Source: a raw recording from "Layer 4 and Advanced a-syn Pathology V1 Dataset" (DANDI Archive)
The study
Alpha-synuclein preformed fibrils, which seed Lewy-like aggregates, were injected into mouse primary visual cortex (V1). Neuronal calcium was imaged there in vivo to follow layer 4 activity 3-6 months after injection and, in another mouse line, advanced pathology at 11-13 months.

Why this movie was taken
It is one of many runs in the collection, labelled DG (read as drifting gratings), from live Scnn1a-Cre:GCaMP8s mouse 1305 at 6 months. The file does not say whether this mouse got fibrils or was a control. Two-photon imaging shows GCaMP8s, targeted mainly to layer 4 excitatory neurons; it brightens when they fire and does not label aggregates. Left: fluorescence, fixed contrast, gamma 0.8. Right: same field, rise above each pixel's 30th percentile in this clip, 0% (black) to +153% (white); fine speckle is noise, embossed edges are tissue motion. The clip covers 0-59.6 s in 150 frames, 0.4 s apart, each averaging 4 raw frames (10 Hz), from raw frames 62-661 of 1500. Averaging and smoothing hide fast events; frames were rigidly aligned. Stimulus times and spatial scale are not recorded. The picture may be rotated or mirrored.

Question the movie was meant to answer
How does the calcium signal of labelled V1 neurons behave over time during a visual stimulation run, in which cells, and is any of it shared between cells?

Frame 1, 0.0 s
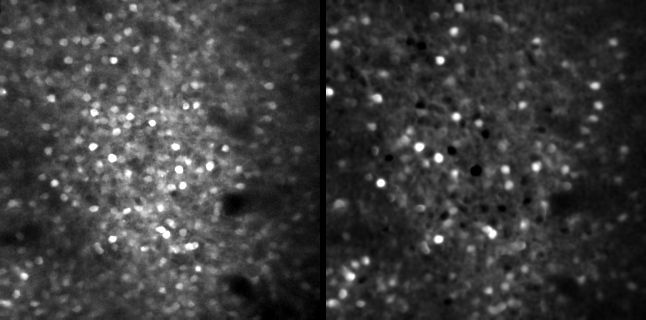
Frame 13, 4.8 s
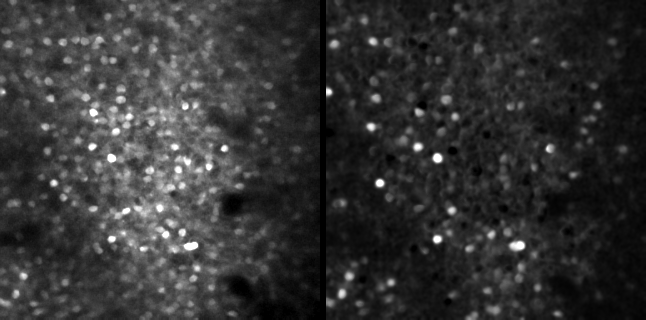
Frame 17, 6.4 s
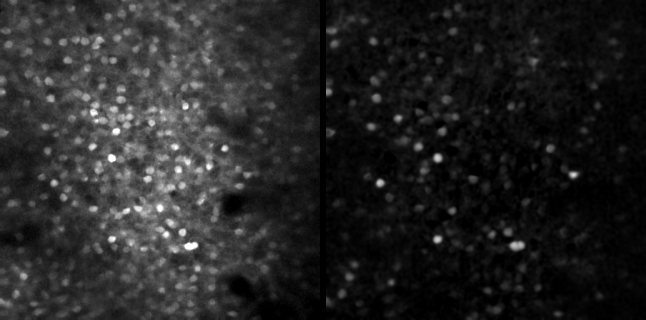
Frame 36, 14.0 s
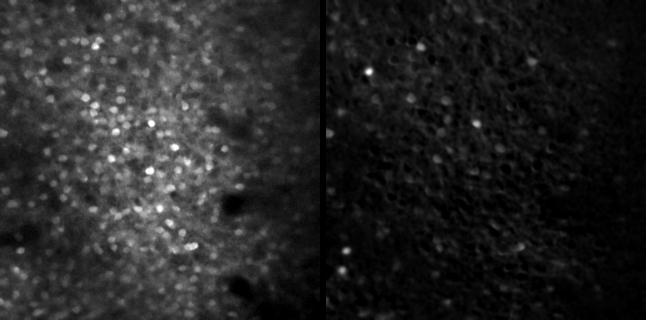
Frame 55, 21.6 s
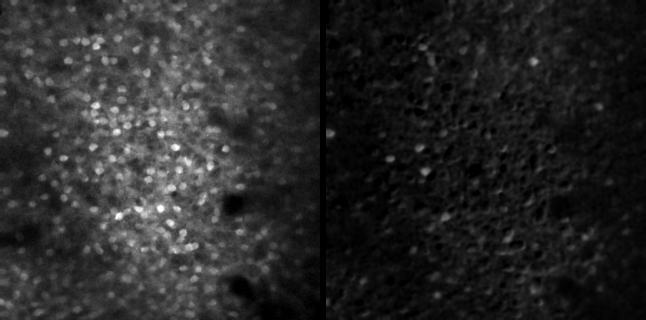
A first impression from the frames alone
Several cells black at the opening become active together near 32 s. At least four of the clearest black somata at 0-4.8 s match the positions of cells raised together at 32.0 s. Two of them, the central and smaller cells, stay raised through the deep lull at 38.8 s. The notes followed only the central cell as dark. This hints at a second group that is low while the opening ensemble fires, through different tuning, competition or inhibition (inference). The grouping is loose: at 56.0 s the smaller cell is bright while the central one is weak. Because black means below a cell's own 30th percentile, later activity is partly guaranteed, but its coincidence in time is not. A slow depth change that brought these cells into focus is an alternative.

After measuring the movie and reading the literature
Some neurons quiet at first brighten close together later
In one recording of a mouse's visual cortex, a few neurons that looked dark while many neighbours were active at the start brightened within a few seconds of each other about half a minute later, once, and what made them do so is untested.

When the clip opens, background neuropil is 1.26 times its later level, and a few somata look black against it. The first reader saw several return as bright cells near 32 s. The four named cells rank 1st, 3rd, 6th and 8th darkest of 398 usable somata, and all are raised in frame 81. But only three of the four rise steeply between 28.4 and 32.0 s; the left cell's main event is at 19.2 s.

The evidence for shared timing is mixed. The most striking count, six of the seven brightest cells at frame 81 coming from the darkest 5%, fails a null that shifts those cells' later traces independently (p=0.999). That null is conservative, but the count cannot be used as proof: large responders fill the top places anyway. Pair correlations, the test the reader proposed, show no excess over matched cells for the darkest three to ten cells and a small one for 20. What survives is the mean trace: the 20 darkest of 489 cells peak together at 30.4 s more than shifted copies (p=0.001-0.004, also after detrending) or matched cells (p=0.017). It depends mainly on seven cells: without them the next 20 show no peak (p=0.30), though 40 do (p=0.019). It is one event in one movie. Busy windows in four of five other movies give similar results, but so do 5 to 12 of 12 arbitrary windows there, so this is not a specific repeat.

Black is relative. The dark cells sit within about +14% to -6% of their own later quiet level, depending on neuropil subtraction. They failed to join the opening event; inhibition is not shown. Processing contributes: the 30th-percentile baseline deepens the blackness of long-active cells, other baselines reduce the frame-81 overlap to three to five of seven, the ceiling hides the central cell's later raw changes, and a 60 s excerpt averaged to 0.4 s cannot show recurrence or exact order. Focus change is unlikely but lacks a z-stack.

The cause is untested. Selective firing to another stimulus or network state is simplest (inference), since most layer 4 neurons respond selectively to gratings and V1 ensembles with active and inactive members are published in PMC11015011. Nothing links this to fibrils, since injection status is unknown. Stimulus times and the 900 raw frames not shown would decide whether the group recurs.

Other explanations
1) Baseline and display artefact as sole account (about 12%): black means below the cell's own 30th percentile, which for the central cell lies in its later raised state (p30 2205, opening mean 1965), and neuropil was 1.26 times later values. Frame-81 overlap shrinks from 6 to 3-5 of 7 with other baselines, so this contributes. Against: circular shifts preserve each trace and still reject independent timing of the mean (p=0.001-0.004).
2) Chance, slow shared trends or choice of frame (about 13%): overlap count fails its null, and generic windows pass in other movies. Against: main-movie peak survives detrending (p=0.001) and only 1 of 12 other windows passes undetrended.
3) Depth or focus change (about 5%): shifts about 0.5 px or less, sharpness 0.0088 at the opening and 0.0084 in frames 73-90, structure at frames 76-90 correlates 0.98-1.00 with blocks after the opening and 0.94 with the opening, where activity also differs. No z-stack.
4) Active inhibition or competition (about 5%): the smaller cell's corrected opening level is below its later 5th percentile (925 vs 1071), but raw values are near equal (1556 vs 1581) and the other five measured are not below. Of 20 dark cells, 1 to 13 are below their later 10th percentile depending on neuropil coefficient.

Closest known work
Nearest: PMC11015011 (opened, passages read): in mouse V1 layer 2/3 during drifting gratings, ensembles have a coactive 'onsemble' and a selectively inactivated 'offsemble'. Same: V1, two-photon calcium, some cells low while others are active. Differs: timed repeats and faster calcium decay as evidence of inhibition; layer 2/3. Left as new: only one unrepeated instance in a recording targeted to layer 4, without stimulus times or shown inhibition. PMC7092962 (opened, passages read): about 90% of layer 4 neurons respond to gratings, with orientation and direction selectivity, making different groups at different times expected. PMC8643497 (opened, passages read): fibril-injected mice, somatosensory layer 2/3, raised activity and whisking-related synchrony; no complementary groups in the passages read. PMC8376248 (not opened, abstract only): stable and transient ensembles in V1 layer 2/3.

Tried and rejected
Six-of-seven overlap as evidence of timing: withdrawn after the shift null. Pair correlation of the 3-10 darkest cells: no excess over matched cells; only 10 cells with linear detrending beat circular shifts (p=0.018-0.019) but not matched cells. Dark-blob detection gave 138 blobs, many dark only relative to neuropil; no significant peak for 4-20, and the 138-blob result (p=0.000) was not used because motion and lulls affect that measure. Opening pattern correlation: weakly negative at 28-34 s (-0.23 at most) but equally so at frames 96-98. Matching somata to the 3-month movie: not convincing. Neuropil autocorrelation: weak 0.26 peak near 7.6 s, too little to infer stimulus timing.

